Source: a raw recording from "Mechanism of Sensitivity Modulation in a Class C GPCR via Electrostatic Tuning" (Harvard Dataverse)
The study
The authors use single-molecule FRET on the mouse calcium-sensing receptor (CaSR), a dimeric class C GPCR. Receptors carrying 4-azido-L-phenylalanine at residue 451, on the upper lobe of the Venus flytrap domain (D451UAA sensor), were click-labelled with Cy3 and Cy5 on HEK293T cells, solubilised in detergent and tethered to a coverslip by a C-terminal tag.

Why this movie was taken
It is the 10 mM Ca2+ sample, one of four fields; the others are 3 mM EDTA (ligand-free control), 5 mM L-Trp, and Ca2+ plus L-Trp. No addition during the movie is recorded. TIRF, 100x; three panels of one area under donor excitation: donor (green, left), acceptor (magenta, middle), merge (right); channel identity and excitation are inferred. An isolated spot is typically one receptor; not all carry both dyes. More acceptor relative to donor means closer dyes, but bleaching and blinking also alter brightness. 300 frames, each the mean of 3 raw frames; about 90 ms per frame, 27 s total (inferred). Only raw frames 1-900 of 4624, cropped, smoothed and background-subtracted. Contrast is fixed, acceptor shown 2.4x brighter; bleaching, drift and donor leakage are uncorrected. Pixel size unknown.

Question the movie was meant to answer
In 10 mM Ca2+, how do donor and acceptor signals of individual receptors compare, and do they change over time?

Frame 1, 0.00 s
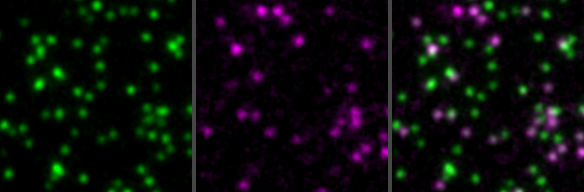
Each isolated spot is probably one calcium-sensing receptor, a dimer that helps the parathyroid and kidney keep blood Ca2+ steady. Each subunit carries an extracellular Venus flytrap of two hinged lobes, linked by a cysteine-rich domain to a seven-helix membrane domain that couples to G proteins. In other structural work, Ca2+ and L-amino acids together favour closed flytraps and a more compact dimer, which brings the membrane domains together. Here residue 451 on each upper lobe carries a dye, so a receptor with one Cy3 and one Cy5 reports the distance between its two upper lobes. Tethered in detergent, each receptor can be followed alone, without cell or G protein.

Ca2+ at 10 mM is far above the roughly 1 mM of blood, so its sites are probably well occupied, but the flytraps need not all be closed: with 20 mM Ca2+ and no added amino acid, cryo-EM still found closed-closed, open-closed and open-open dimers (PMC8115157). The movie probes whether single receptors hold one state or keep fluctuating. The receptors are heterogeneous at this moment. Many show donor alone, as expected if random labelling made Cy3-only dimers, although dark Cy5 or widely separated dyes would look similar. A minority show both dyes, and a few are dominated by acceptor, consistent with closer lobes. One frame cannot reveal switching, and crowded clusters cannot be read as single receptors.

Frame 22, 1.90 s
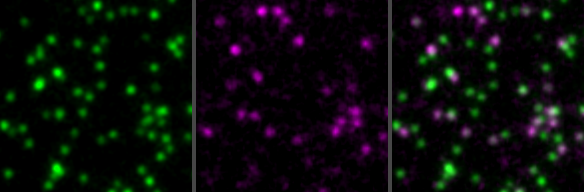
Most receptors hold their donor–acceptor balance over these two seconds, including the acceptor-dominated pair, so any larger lobe movements in them are either rare or too fast for 90 ms averaging. The clear changes are abrupt and belong to individual receptors.

Two receptors, one near the lower edge at 1.3 s and one in the lower pair beside the crowded cluster at 1.5 s, lose acceptor signal while their Cy3 brightens. The Cy3 is no longer passing energy to Cy5, which supports true FRET in these receptors. Such a complete, so far unreversed loss is probably Cy5 bleaching or a long dark state; a large separation of the upper lobes would look similar.

Other losses begin with the donor. A receptor at the field's edge loses its Cy3 and most of its strong acceptor in the same step near 0.3 s, as expected if Cy3 stops exciting Cy5 or the receptor detaches. A Cy3-only receptor at upper left goes dark at 0.9 s and another at upper right by the end, probably through dye bleaching. The bright dual-signal site at upper left begins to lose Cy3 and acceptor together in the last frame. None of this establishes conformational switching.

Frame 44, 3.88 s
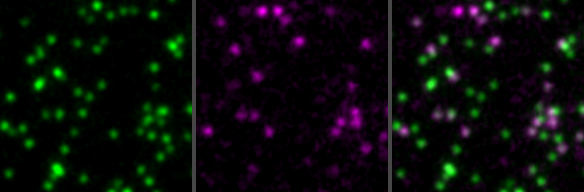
Most receptors again keep their donor–acceptor balance, including the acceptor-dominated pair, so no field-wide rearrangement of the flytraps is visible in steady Ca2+. The changes are isolated and mostly losses.

An isolated dual-signal receptor above and left of the crowded cluster loses Cy3 and acceptor together just before 2.5 s, and a fainter one left of the cluster does the same near the end. Joint loss fits a donor that stops emitting: without excited Cy3, Cy5 gets no energy and also goes silent. Cy3 bleaching is likely, though blinking or detachment could look the same; lobe separation should have left Cy3 brighter. The upper-left site completes a partial version by 2.0 s: Cy3 and acceptor there each fall by about 40% in one step, so one FRET pair of an overlapping group probably lost its donor. A Cy3-only receptor also goes dark around 3 s.

Two other acceptor changes differ. At the lower edge, a receptor's acceptor switches off at 3.0 s while its Cy3 rises slightly, probably Cy5 loss, though the field's border cuts this spot. At the cluster's lower-left edge, acceptor brightens briefly and falls back near its starting level at about 2.6 s with Cy3 nearly steady, so crowding or dye photophysics explains it better than lobe separation.

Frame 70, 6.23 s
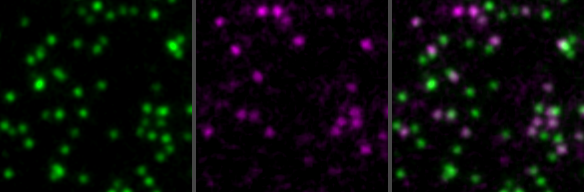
The receptors with both dyes mostly keep their donor-acceptor balance through six seconds in Ca2+, including the acceptor-dominated pair. Their upper lobes show no lasting separation or approach that this movie can resolve, though faster motions could be averaged out.

Cy3 losses dominate. The most informative is near the lower edge: the receptor that lost its acceptor in the opening seconds while its Cy3 brightened now flickers and loses that Cy3 between 5.6 and 6.0 s. Acceptor loss followed by donor loss fits one Cy3-Cy5 receptor whose dyes bleached in turn, and favours Cy5 bleaching over lobe opening. A Cy3-only receptor at mid-left goes dark between 4.2 and 4.7 s while its close neighbour stays lit, and another, above the crowded cluster, fades near the end. Bleaching is likely, but blinking or detachment remains possible.

Around 5.1–5.4 s, a bright Cy3 source at upper left drops abruptly while the adjacent acceptor persists without a clear gain. Closer lobes should have brightened Cy5, so one of several overlapping Cy3 dyes probably went dark; the elongated Cy3 signal left behind fits more than one emitter. Cy3 within the cluster falls similarly after 5.4 s. The bright lower-left source also drops partway by 4.7 s, consistent with losing one of several Cy3 dyes.

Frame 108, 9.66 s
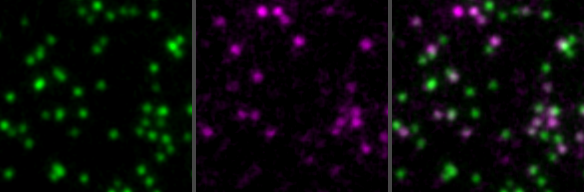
Receptors with both dyes again mostly hold their donor-acceptor balance, so these nine-plus seconds show no lasting, resolvable rearrangement of the upper lobes in Ca2+. The acceptor-dominated pair and the other well-isolated dual-signal receptors stay lit, and their acceptor flicker has no clear opposing Cy3 change.

The informative event is a recovery. Above the crowded cluster, Cy3 returns between 6.8 and 7.4 s where a Cy3-only receptor had apparently gone dark, and it stays on. The earlier reading of bleaching there is therefore probably wrong: the Cy3 likely entered a reversible dark state, although a new receptor landing at the same spot is possible. With no acceptor signal, it reports nothing about lobe distance.

Cy3 within the cluster also brightens sharply around 7.4 s and has fallen back by 7.95 s. The nearby acceptor persists, so Cy3 blinking explains this better than lobe separation.

Two other Cy3-only receptors go dark, one in the upper field by 7.95 s and one in the lower left by 8.5 s, probably through bleaching.

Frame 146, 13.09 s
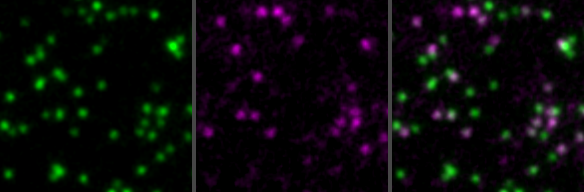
Most receptors carrying both dyes still keep their donor-acceptor balance, so the upper lobes show no shared separation in steady Ca2+. The exception worth following is in the acceptor-dominated pair. Near 12.6 s one member's acceptor falls by about a fifth while its very faint Cy3 roughly doubles, a small reciprocal shift that holds to the end of this interval. Slightly wider lobes would do this, but so would a change in Cy5 photophysics.

The largest change is in the upper centre, where a receptor loses about 70% of its Cy3 at 11.8 s as its acceptor abruptly falls by nearly half. A lobe opening should have brightened Cy3. Either one of two overlapping receptors went dark, or the donor entered a dimmer state that still feeds Cy5. Direct Cy5 excitation is unlikely to supply all the remaining acceptor, because other receptors that lost Cy3 kept much less.

The Cy3-only receptor above the cluster that recovered earlier is dark again by 11.4 s, which fits a blinking dye that has relapsed or finally bleached. Two more Cy3 signals, near the lower edge and at the cluster's lower right, vanish by 10.9 s, and another at lower left fades after 12 s. The bright mid-left Cy3 source drops partway by 10.8 s without lasting acceptor gain, suggesting more than one Cy3.

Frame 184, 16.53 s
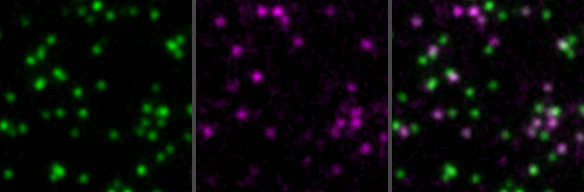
One receptor site stands out. The upper-left acceptor brightens abruptly at 13.2 s, stays high for about three seconds, then falls back near 16.4 s. Cy3 there rises by about half in the first step and falls again in the second, together with the acceptor. Lobes moving closer would dim Cy3, so this is better explained by one FRET pair whose Cy3 leaves and re-enters a dark state, carrying its Cy5 on and off, above a second emitter that stays lit.

The acceptor-dominated pair also blinks. The member whose balance had just shifted loses most of its acceptor and its faint Cy3 for about 0.4 s, from 13.2 to 13.6 s, then returns with the slightly more donor-rich balance. Joint loss again points to the donor; the shift that outlasts the blink could be lobe spacing or altered dyes.

At mid-left, the right-hand member of a dual-signal pair loses its acceptor and about 40% of its Cy3 together at 16.25 s. Lobe separation or simple Cy5 bleaching should have brightened Cy3, so a FRET pair's donor probably went dark beside a second Cy3. The bright upper-right source loses Cy3 between 15.4 and 16.0 s while its acceptor persists, probably because a neighbouring Cy3 went dark.

Most other dual-signal receptors keep their balance in steady Ca2+.

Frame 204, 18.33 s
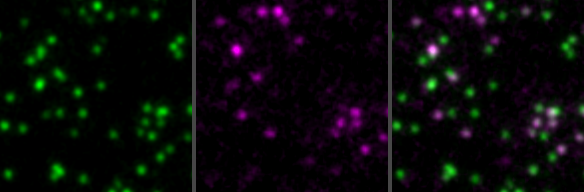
The upper-left site has switched again. Its acceptor jumps between 17.6 and 17.9 s and stays high, so the earlier step was not a one-off. Lobes swinging closer should have dimmed Cy3, yet Cy3 there rises by about a third in the same frames. This fits two overlapping receptors, one high-FRET with a blinking Cy3 that brings its Cy5 on and off with it; a lobe movement would need a second Cy3 to switch on at the same moment.

Three other sites lose donor and acceptor together: the upper-right source and the faint receptor above the cluster between 17.7 and 18.1 s, and the middle of the left-edge trio at 18.15 s. In each, Cy3 probably bleached or went dark, or the receptor detached; opening lobes would have left Cy3 brighter. The upper-right loss, with other Cy3 still lit, supports the earlier reading of several neighbouring donors.

The remaining dual-signal receptors, including the acceptor-dominated pair, show no lasting change in lobe spacing.

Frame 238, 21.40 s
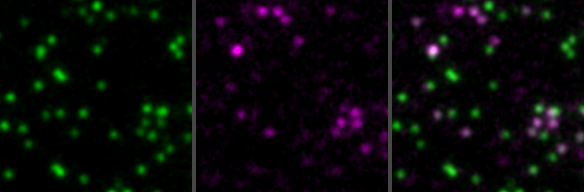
One receptor now gives the clearest FRET signature since the opening seconds. In the close Cy3/dual-signal pair below the upper-left site, the lower-right member loses its acceptor between 20.9 and 21.4 s while its Cy3 brightens. Energy that had been reaching Cy5 now leaves as donor light, so its dyes had been close enough to transfer. Cy5 bleaching or a dark state is likely. A large opening of the upper lobes would look similar, and too little time has passed to test for recovery.

The upper-left site's acceptor stays high throughout, so its latest bright state has lasted over three seconds; an adjacent Cy3-only receptor goes dark by 19.9 s. Another Cy3-only receptor disappears by 19.3 s, and the bright mid-left source drops partway then, again suggesting several donors. At lower left, Cy3 returns at 20.0 s exactly where one had faded near 13 s, and persists. The earlier loss there was probably a seven-second dark state rather than bleaching, though a new receptor landing at the same spot is possible.

The other dual-signal receptors show no lasting change in lobe spacing.

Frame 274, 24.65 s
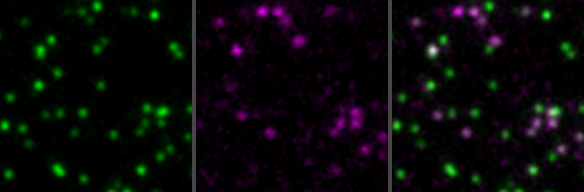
Three receptors change between 24.2 and 24.7 s, each differently. In the close pair below the upper-left site, the lower-right member's acceptor never recovers and its Cy3 now vanishes in one step. Acceptor loss followed by a single donor loss fits one Cy3-Cy5 receptor whose dyes bleached in turn, and favours Cy5 bleaching over lobe opening.

The upper-left acceptor drops by about a third while Cy3 there brightens, the reciprocal change its earlier steps lacked. The acceptor lands close to the level it had when the blinking pair was dark, so that pair's Cy5 has probably stopped emitting; lobe separation remains possible at this crowded site.

In the upper centre, the receptor that dimmed near 11.8 s regains its full Cy3 and brighter acceptor together. Its donor had therefore probably been in a long dim or dark state rather than bleached, with Cy5 still close enough to receive energy.

At the right edge, an acceptor switches off near 22.1 s without a clear Cy3 gain. Cy3-only signals disappear within the cluster at 21.7 s, from the upper field near 23.8 s and from the right-hand trio at 24.0 s. Most other dual-signal receptors, including the acceptor-dominated pair, keep their balance.

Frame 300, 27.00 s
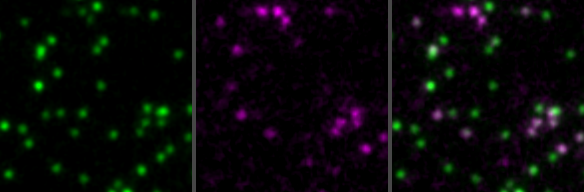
The upper-centre receptor whose Cy3 had just returned now completes the test of its FRET. By 25.0 s its acceptor collapses to a faint remnant while its Cy3 nearly doubles, and both changes persist. The dyes had been close enough to transfer energy. The acceptor falls well below the level it had kept during the long dim state, so the signal left through that period probably came from this same Cy5 rather than a neighbour. Cy5 bleaching is the simplest cause, but a large separation of the upper lobes would look the same over two seconds.

The upper-left acceptor flickers, dipping near 26.0 s and at the end, but never regains the high level it held before 24.3 s, and Cy3 there stays raised. Its reciprocal change has therefore lasted almost three seconds, as expected for Cy5 loss; lobe separation is not excluded.

Cy3 also disappears from one upper-right receptor, one of two adjoining lower-left emitters, and a left-edge receptor, while another at lower left brightens and stays on. These fit dye bleaching or blinking.

The remaining dual-signal receptors, including the acceptor-dominated pair, end without further resolvable lobe rearrangement in Ca2+; faster motions stay hidden.

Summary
The calcium-sensing receptor is a dimer whose two Venus flytraps bind Ca2+. In other work, closing them compacts the dimer and brings together the membrane domains that signal to G proteins. Here, dyes on the upper lobes report their spacing in single receptors already held in 10 mM Ca2+.

Most dual-signal receptors kept their donor–acceptor balance while emitting. Isolated, abrupt changes accumulated. Two receptors lost acceptor while Cy3 brightened before 1.9 s, as did one near 21.2 s; in one of the first two (by 6.0 s) and in the last (24.6 s) Cy3 then vanished, fitting sequential bleaching. An upper-centre receptor lost most of its Cy3 and nearly half its acceptor at 11.8 s, regained both near 24.5 s, then showed the reciprocal change by 25 s. At an upper-left site Cy3 and acceptor switched together, down at 1.9 s, up at 13.2, down at 16.4 and up at 17.7 s, before a lasting reciprocal change at 24.3 s. One member of the acceptor-dominated pair shifted slightly toward donor near 12.6 s. Many other receptors lost Cy3 alone or both signals, and a few Cy3 signals returned, so dye photophysics explains most changes, though some could hide lobe movement.

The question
Partly. Individual receptors differ: many show donor alone, a minority show both dyes, and a few are mostly acceptor (0 s). Cy3-only spots say nothing about lobe distance. The remaining dual-signal receptors mostly keep similar balances at 6.23, 13.09, 21.40 and 27.00 s, so no shared rearrangement is visible. Reciprocal changes before 1.9 s, near 21 s, at 24.3 s and by 25 s support real energy transfer, but acceptor bleaching could cause all of them. The upper-left steps before 24 s moved both signals the same way, as donor blinking does. Uncorrected intensities give no distances, and motions faster than 90 ms are averaged. Opening balances in the ligand-free EDTA field overlap with these (median apparent acceptor fraction about 0.43 in 29 receptors against 0.41 in 22 here), so these samples do not show that Ca2+ sets the states.

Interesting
1. The most acceptor-rich member of the pair lost about a fifth of its acceptor near 12.6 s while its faint Cy3 roughly doubled. It went dark for about 0.4 s from 13.2 s, came back with the new balance and kept it to 27 s. Its lobes may have moved slightly apart; low confidence, because a change in either dye would look similar. Alternating donor and acceptor excitation would show whether Cy5 itself changed, and a disulphide locking the lobes should abolish a true movement.

2. The upper-left site switched Cy3 and acceptor on and off together. Blinking of one FRET pair's Cy3 beside a second receptor fits best; moderately sure. Sparser tethering and a changed photostabiliser should alter the rate if it is blinking.

3. The upper-centre receptor regained Cy3 and acceptor together after about 13 s, and one later step removed nearly all its acceptor. Its lobes were probably close before and after a long donor dim state; moderately sure, since a second receptor could contribute. Direct Cy5 excitation during the dim period would test this.

